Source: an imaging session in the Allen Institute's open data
# Seen but not reported: visual cortex in a mouse that sat out its task

This mouse had been trained to lick for water whenever a picture changed. On this day she licked in time for 4 of 317 changes. She ran for about six minutes and then sat for the rest of the hour, shifting her body every few seconds.

The upper layers of her primary visual cortex went on identifying the pictures almost perfectly, and her body reacted to changes that her tongue ignored. What stillness altered was the way the cortex handled each picture. In the running mouse, a flash produced one clean pulse of activity. In the sitting mouse, it produced a weak pulse, a lull and often a rebound, as part of a rhythm near 3.5 Hz. When she fidgeted by a couple of centimetres, that rhythm was interrupted and the visual response nearly doubled for about a second.

## The circuit and the experiment

Excitatory neurons in layer 2/3 of primary visual cortex combine visual input from layer 4 with local inhibition and with signals about movement and arousal. They send the result to higher visual areas. Here 560 of them were imaged together, 175 µm deep in a patch about 400 by 350 µm, in a four-month-old female. They carried the slow calcium indicator GCaMP6s, which brightens when a cell fires, so cells that never fired would have been missed. The surrounding mesh of axons and dendrites, the neuropil, gave a second, pooled measure of local activity.

One of eight natural images flashed for 250 ms every 750 ms, with grey in between, and repeated until another took its place. About 4% of flashes were omitted. The mouse had met this image set in six earlier sessions, so it was no longer new. Five minutes of blank grey screen came before and after the hour-long task, and a 30-second film played ten times at the end.

Responses below are percentage rises in a cell's fluorescence, allowing for neuropil light, for the afterglow of earlier firing and for a steady 2 Hz flicker of about 3%, presumably from the instrument. "Tuned cells" are those driven by a given image, about 18 per image, identified on different trials from the ones measured. All measurements come from this one session. Other people's results are marked as such.

## A few cells carry each picture

About half the neurons (285) responded detectably to the first flash of at least one image, and 349 did so if repeats are included. Most responses were tiny, and counting only distinct calcium events leaves about 200 responsive cells. Only 93 cells, 17%, exceeded 5%. Each image drove between 8 and 23 cells that strongly on its first flash, and nine in ten of these were strongly driven by that image alone.

This thin code was very reliable. A single flash's activity identified the image on 99% of the missed changes, where guessing gives 12.5%. It still did so on 95% of repeats while the mouse was motionless.

The film reliably drove 169 cells. Responding to the still images said almost nothing about responding to the film: 31% of image-responsive cells followed it, as did 29% of the others. Even the strongest image cells had no clear advantage. The likely reason is narrow selectivity. Each cell needs a particular pattern in a particular place, and any small set of pictures supplies that for only a few.

## The mouse reacted to changes she did not report

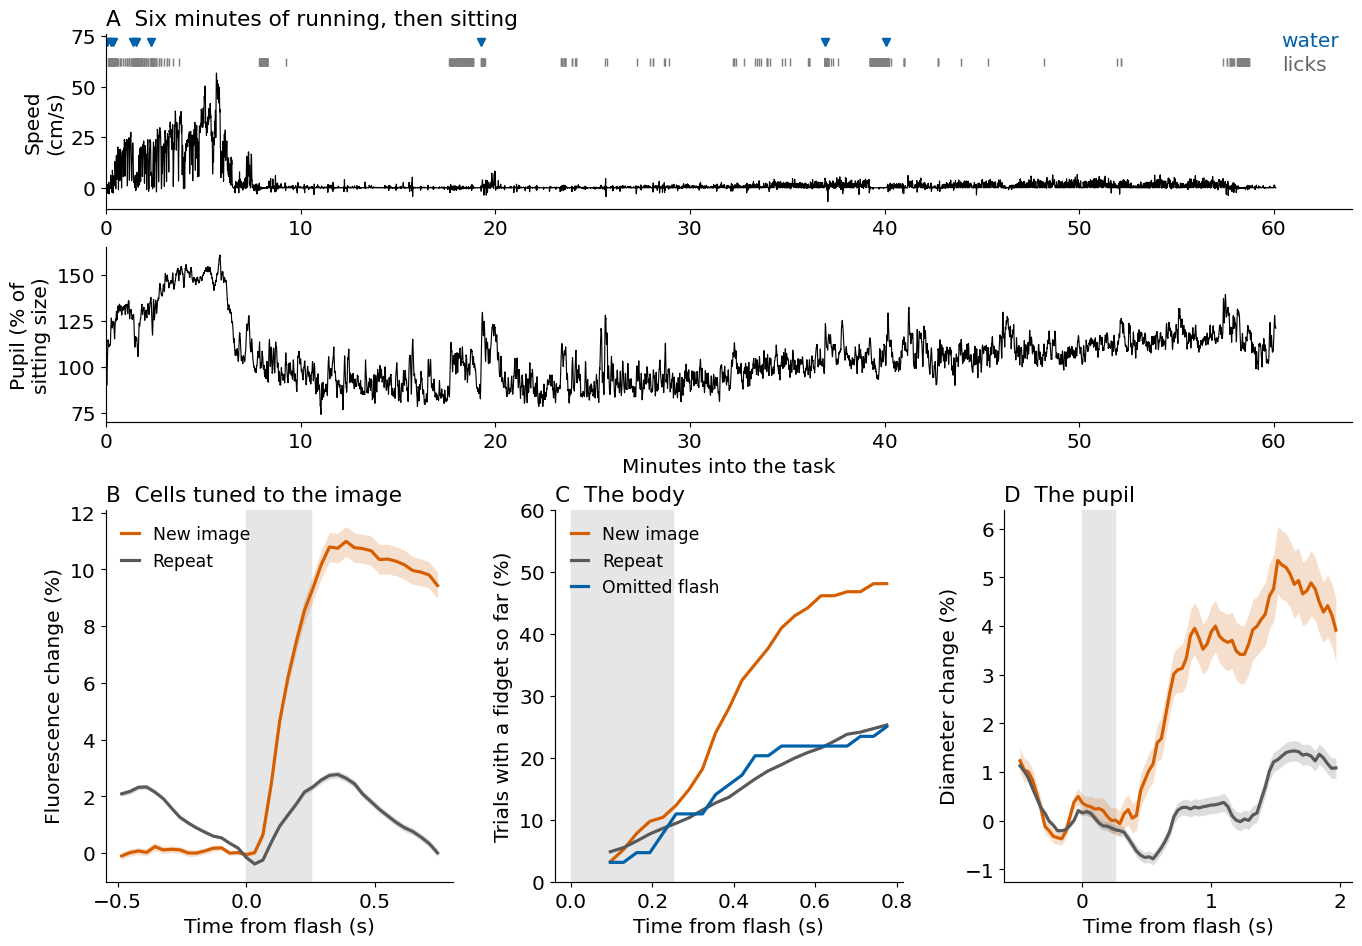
Licking had come loose from the pictures (panel A, where five of the nine water drops were given free at the start). The mouse licked 861 times during the task, mostly in bouts, but began licking after only 1.6% of changes, about as often as after repeats. Her four successes may have been luck.

The changes nevertheless got through. Tuned cells began to brighten 65 to 100 ms after a changed image appeared (panel B, which leaves the afterglow in and so understates the response to repeats). Population activity distinguished a change from the repeat just before it on 76% of single flashes, against 50% by chance.

Then the body answered (panel C). When the mouse had been still for a second, she moved the wheel within 0.8 s on 48% of 154 changes, compared with 25% of 1,219 repeats and 25% of 64 omissions. These fidgets began a median 0.36 s after the change and covered about 2 cm. Small shifts of the brain under the microscope, an independent sign of body movement, showed the same doubling, 42% against 21%. The excess was present early and late in the sitting period. The pupil widened by 3.5% after changes and 0.1% after repeats (panel D), mostly on trials with movement.

Movement did not create the cortical change signal. On trials with no fidget, tuned cells still gave 8.2% to a change and 4.8% to a repeat. Nor did their signal clearly decide the movement: their earliest response was only slightly and unreliably larger before a fidget.

The failure therefore probably lay beyond the sensory representation, in motivation or in the link from detection to licking. The fidget could be an orienting reflex or a remnant of the trained response. The recording cannot tell which, or whether it passes through this cortex at all.

## In stillness, each flash leaves a lull and a rebound

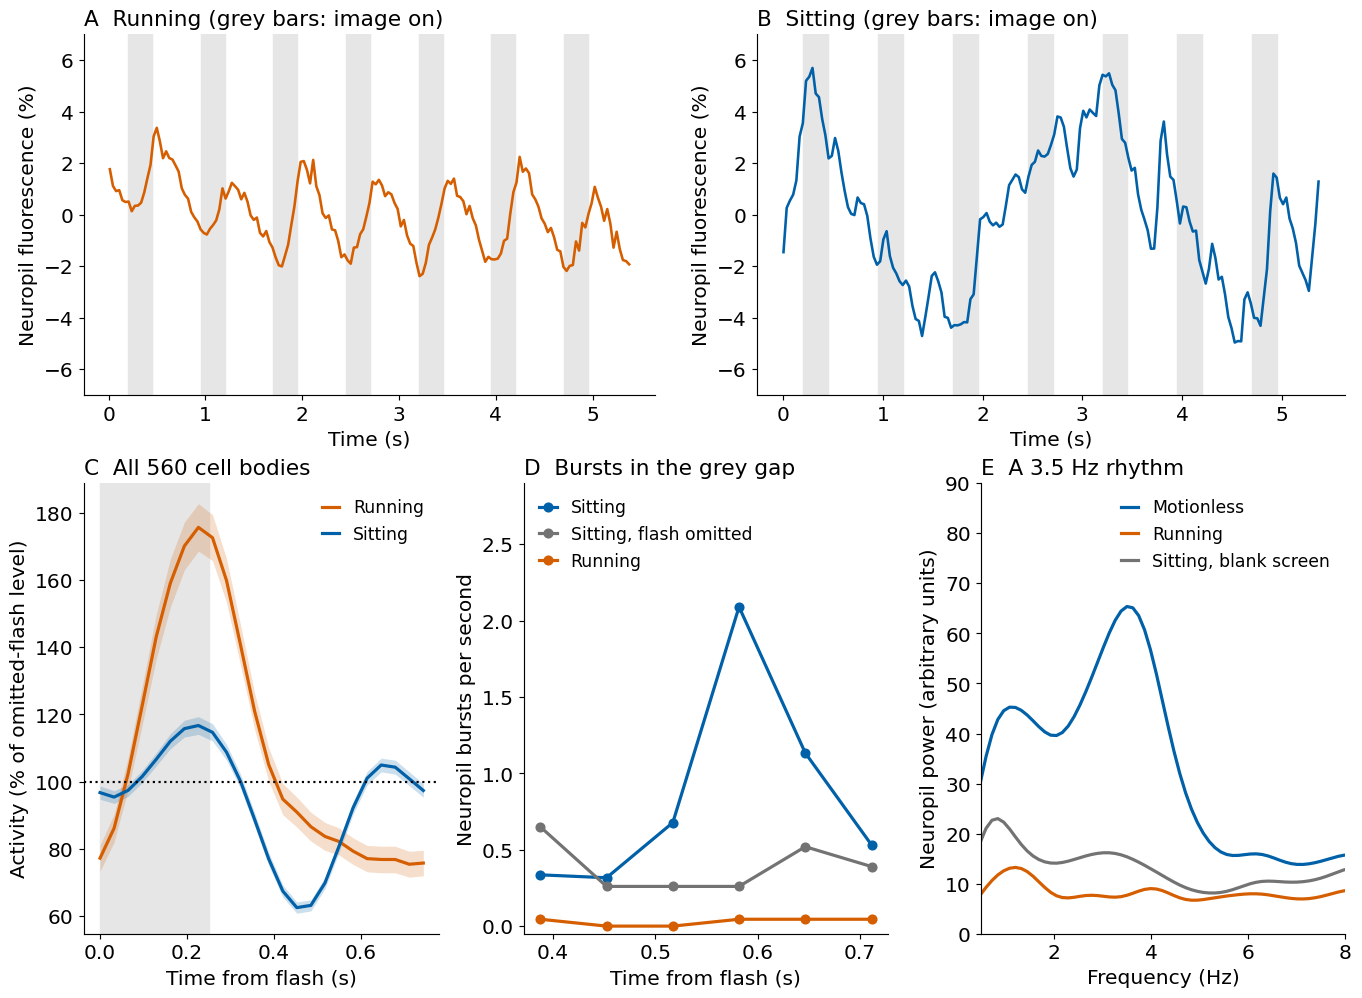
While the mouse ran, early in the task and with a wide pupil, the neuropil rose with each flash and decayed smoothly until the next (panel A). While she sat, it was dominated by slow swells and sharp bursts, many of them falling in the grey gaps (panel B shows a stretch rich in them).

The cell bodies changed in the same way (panel C). Take as 100% their summed activity when a flash was omitted in the sitting mouse. During running, a repeated image raised activity to 176%. During sitting it reached only 117%, fell to 63% about 200 ms after the image vanished, and recovered to 105% another 200 ms later. Over the whole cycle, a repeated picture added no net activity to the resting population. It changed which cells fired and when.

On single trials the recovery often came as an abrupt burst, a neuropil brightening of 2 to 3%. Its timing was tight: 0.60 s after image onset, with half of all bursts between 0.57 and 0.63 s (panel D). Bursts followed 30% of repeats during sitting, 40% when the mouse was entirely motionless, and 1% during running. Within the sitting period, they followed 39% of flashes when the pupil was smallest and 19% when it was largest.

The bursts belonged to a loose rhythm that peaked at 3.5 Hz once the afterglow and the average flash response were set aside (panel E). In the motionless mouse this band held seven times the power it had during running. It also held four times the power seen on a blank screen at a similar pupil size, where a weak version persisted. Stimulation thus amplified a rhythm of the resting cortex. It appeared during the film too, so it was not simply an echo of the flash rate.

Because the burst comes just before the next flash, it could be mistaken for anticipation. But after an omitted flash, when the next image was equally due, bursts fell to 11% and lost their sharp timing. They are an after-effect of the last picture, of either its arrival or its disappearance. Brain movement does not explain them either, since they followed 45% of flashes during which the tissue stayed in place.

The bursts were much clearer in the neuropil than in cell bodies. Only 1.5% of cells showed a calcium event during one, compared with 1.0% in gaps without a burst. Cells tuned to the preceding image and cells tuned to other images both joined in, so a burst was not a selective replay.

Other work has described visually evoked 3–5 Hz voltage oscillations in mouse visual cortex (Einstein et al., 2017) and tied this rhythm to the loop between thalamus and cortex (Nestvogel and McCormick, 2022). Similar oscillations grow as stimuli become familiar (Gao et al., 2021). A plausible mechanism here is that each flash recruits inhibition, after which resting thalamic cells fire a rebound volley that reaches many cortical synapses but makes few cells fire. The thalamus was not recorded, so this is a guess. The voltage oscillations were reported to dampen visual responses. Here a burst did not weaken the tuned cells' response to the next flash once movement and pupil size were taken into account, although a calcium burst is only an indirect sign of such an oscillation.

## Around a fidget, the visual response nearly doubles

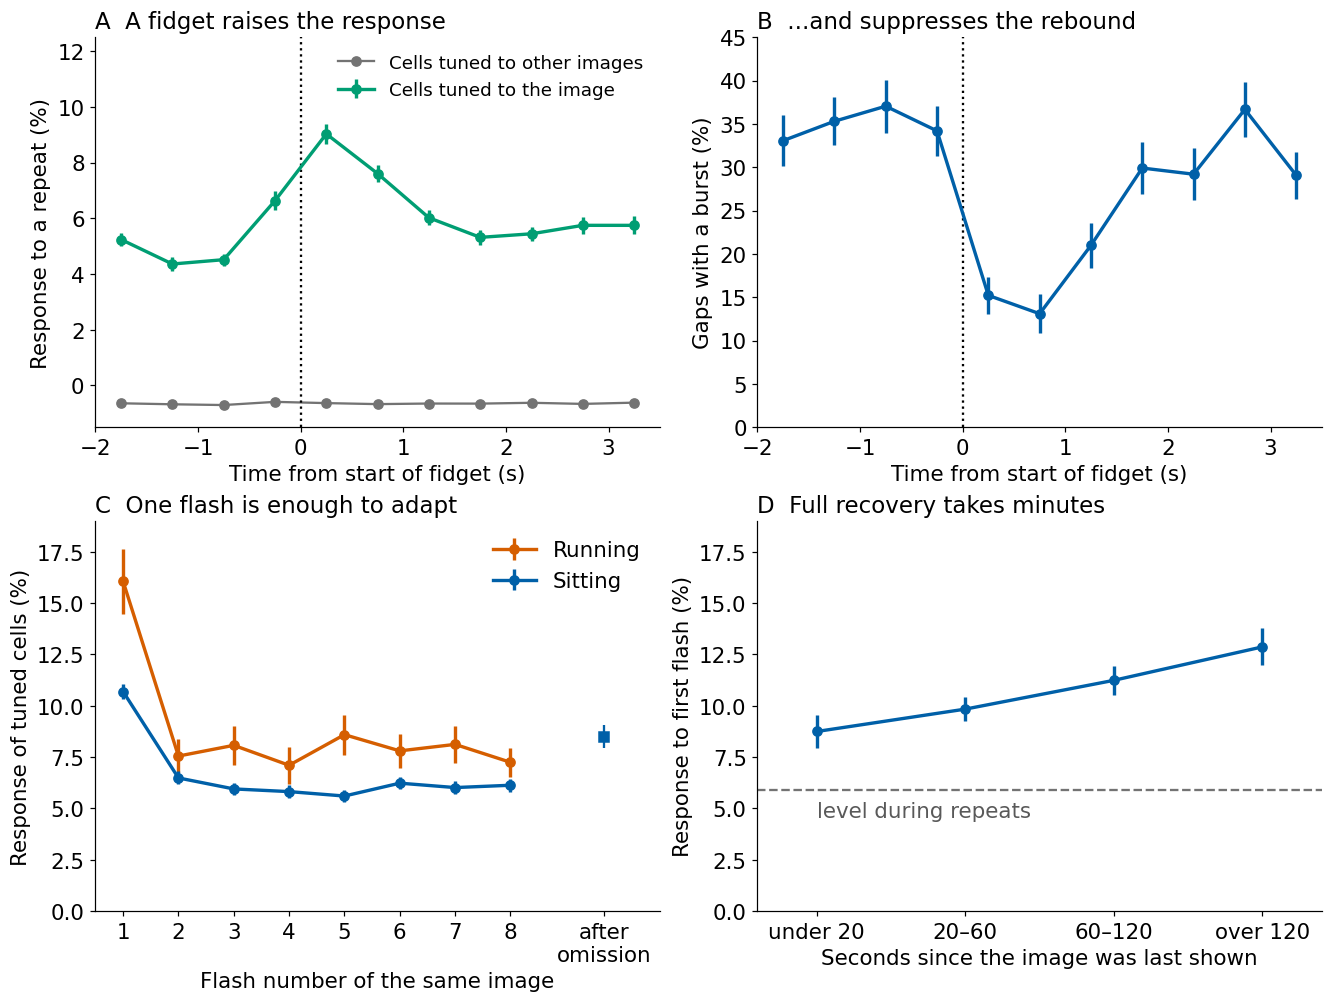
The sitting mouse started a fidget about 12 times a minute. The response of tuned cells to a repeated image rose from 4.5% in the stillness before a fidget to 9.0% just after its start, and was nearly back within two seconds (panel A). Over the same interval, rebound bursts fell from 37% of gaps to 13% and then returned (panel B). The response began to grow a fraction of a second before the wheel registered movement, so the movement itself need not be the cause.

This behaved like a change in gain. Cells tuned to other images gained almost nothing, and tuned cells gained nothing if the flash was omitted. The boost appeared in 92% of 107 dependable pairings of a cell with its image. It held within single runs of the same image, away from eye movements, and when the brain barely shifted.

For repeats, speed mattered surprisingly little. They evoked 4.8% in the motionless mouse, 8.1% while she fidgeted at under 2 cm/s, and 7 to 8% while she ran at about 20 cm/s. First flashes, however, evoked about a quarter more during running than during fidgets. Running was confined to the start of the session, so the comparisons with it are loose. The fidget effect rests on hundreds of interleaved episodes. Among sitting trials, pupil size added nothing once movement was known.

Running is known to amplify visual responses (Niell and Stryker, 2010). However, a large survey of passively viewing mice concluded that fidgets do not modulate them (Ramadan et al., 2022). This mouse differs, although her fidgets were defined by the wheel and may not be the same behaviour. A likely explanation is that a brief arousal signal accompanies each movement and pulls thalamus and cortex out of their resting rhythm. Such a signal would have most effect in an animal as quiet as this one.

## Cells remember an image for a second, and for minutes

One flash produced nearly all the adaptation (panel C above). In the sitting mouse, tuned cells gave 10.7% to the first flash, 6.5% to the second and 5.9% to later ones. During running the first step was from 16.1% to 7.6%. Repeats were weaker than first flashes in 95% of cell–image pairings. The exact depth depends on how fast the indicator is assumed to fade, with repeats retaining between a half and three quarters of the first response.

Part of the loss recovered quickly. One omitted flash, which lengthens the grey gap from 0.5 to 1.25 s, restored the next response to 8.5%, about halfway.

The rest took far longer (panel D). An image returning after less than 20 s evoked 8.7%, hardly more than after a single omission. One that had been away for over two minutes evoked 12.9%. The response grew by 0.9 ± 0.2 percentage points for each doubling of the absence, with image identity, movement and time in the session held constant. Six of the eight images showed the trend.

This was not general surprise, because cells tuned to other images were barely affected and the mouse moved no more after long absences. The advantage was also gone by the second flash. The first response to a picture thus carries a trace of how long ago it was last seen, even after several other pictures have intervened. It would make a poor clock, since absence explained only about a tenth of the variation between first responses to the same image.

Modelling of this task has shown that depressing synapses can supply the memory needed to detect a change (Hu et al., 2021). That fits the fast component. The slow one suggests a second process in the pathway for each image, perhaps a slower form of synaptic depression. Both operated in an animal that was earning almost no reward.

## Some cells work hardest when the screen is blank

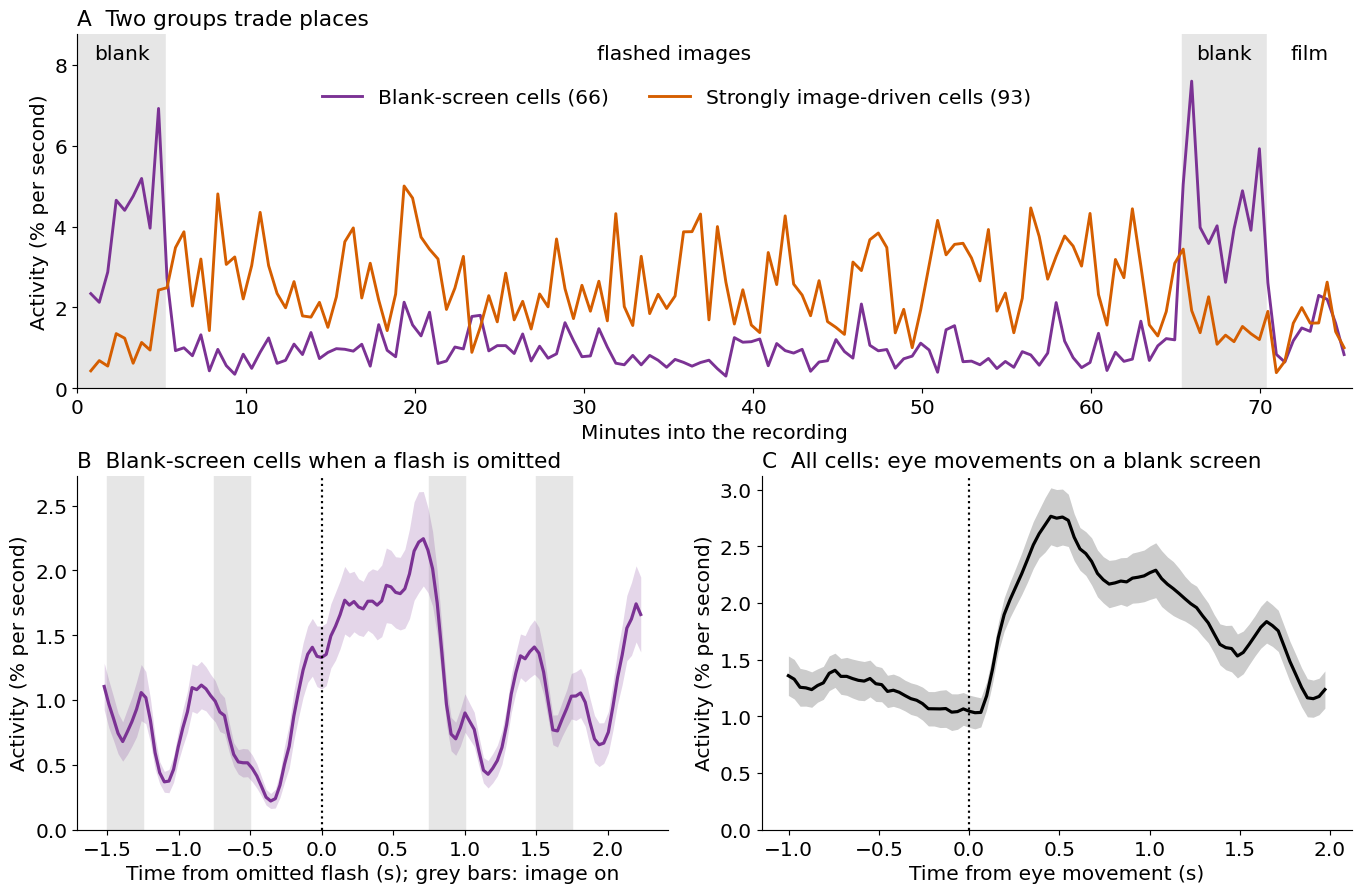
Removing the images did not quieten the population. Mean activity on the first blank screen about equalled that during the sitting part of the task, and on the second it was about 50% higher. Different cells supplied it (panel A).

Sixty-six cells, 12%, were active on the opening blank screen and at least halved their activity under the flashes. An hour later the preference held. When the screen went blank again, the typical one became 2.9 times as active as late in the task, whereas the typical remaining cell changed little. The typical strongly image-driven cell dropped to 0.4 times its task level. The film pushed the blank-screen cells back down to about a third. Their return argues against bleaching or drift, and it occurred at a similar pupil size, with the mouse motionless and away from eye movements.

A single omitted flash roughly doubled their activity (panel B). This could pass for a signal that an expected image is missing. Yet the rise began before the flash was due, continued until the next image cut it off, and stayed below the level the cells reached on a blank screen, where no flash was due. The simpler reading is that every picture recruits inhibition onto these cells and an omission gives them longer to escape. VIP interneurons are known to ramp up during omissions in this task (Garrett et al., 2020) and could assist that escape by inhibiting other interneurons. They were not recorded here.

## Activity without pictures follows the eyes and body

A quarter of the cells, 149, were not detectably driven by either the images or the film. They produced a median of 36 large calcium transients over the session, against 33 in image-responsive cells, although truly silent cells would not be in the sample. Twenty-four of them were blank-screen cells. Around fidgets, 27% became more active, no larger a share than in the rest of the population, so they were not a dedicated movement class.

Spontaneous activity showed little trace of the pictures. The activity of strongly driven cells that preferred the same image was correlated at about 0.1 during the task, when they shared a stimulus. On the blank screen their correlation was about 0.01, indistinguishable from that of cells preferring different images. It was no higher after the hour of viewing than before. Ten minutes of sparse activity could hide weak coupling, but the image groups did not reappear as strong ensembles.

Eye movements did organise that activity (panel C). After 44 rapid gaze shifts on the blank screen, population activity rose 1.8-fold on average and peaked at about 0.45 s. More than half of the shifts came with a movement of the wheel, but the rise was as large without one. Ninety-seven cells were activated. Between about 20 and 95 distinguished the two horizontal directions, depending on how weak a signal is counted, in each case at least ten times the number expected by chance. Some preferred one direction and some the other, which a general rise in arousal cannot easily explain. Other work has traced a direction-specific eye-movement signal in this area to the pulvinar nucleus of the thalamus (Miura and Scanziani, 2022). That input is a candidate here, although the edges of the screen also move across the retina with each gaze shift.

## What this session suggests

In this patch of cortex, which cells fired depended on the picture, and that code survived an hour of not performing the task. How strongly they fired depended about as much on whether the mouse had just moved as on whether the picture had just changed. Her long spell of sitting was a rapid alternation between a rhythmic, low-gain state and second-long episodes of high gain, and a changed picture could itself set off one of those episodes. With only four earned rewards, the session cannot show what this circuit does differently when the mouse chooses to answer.

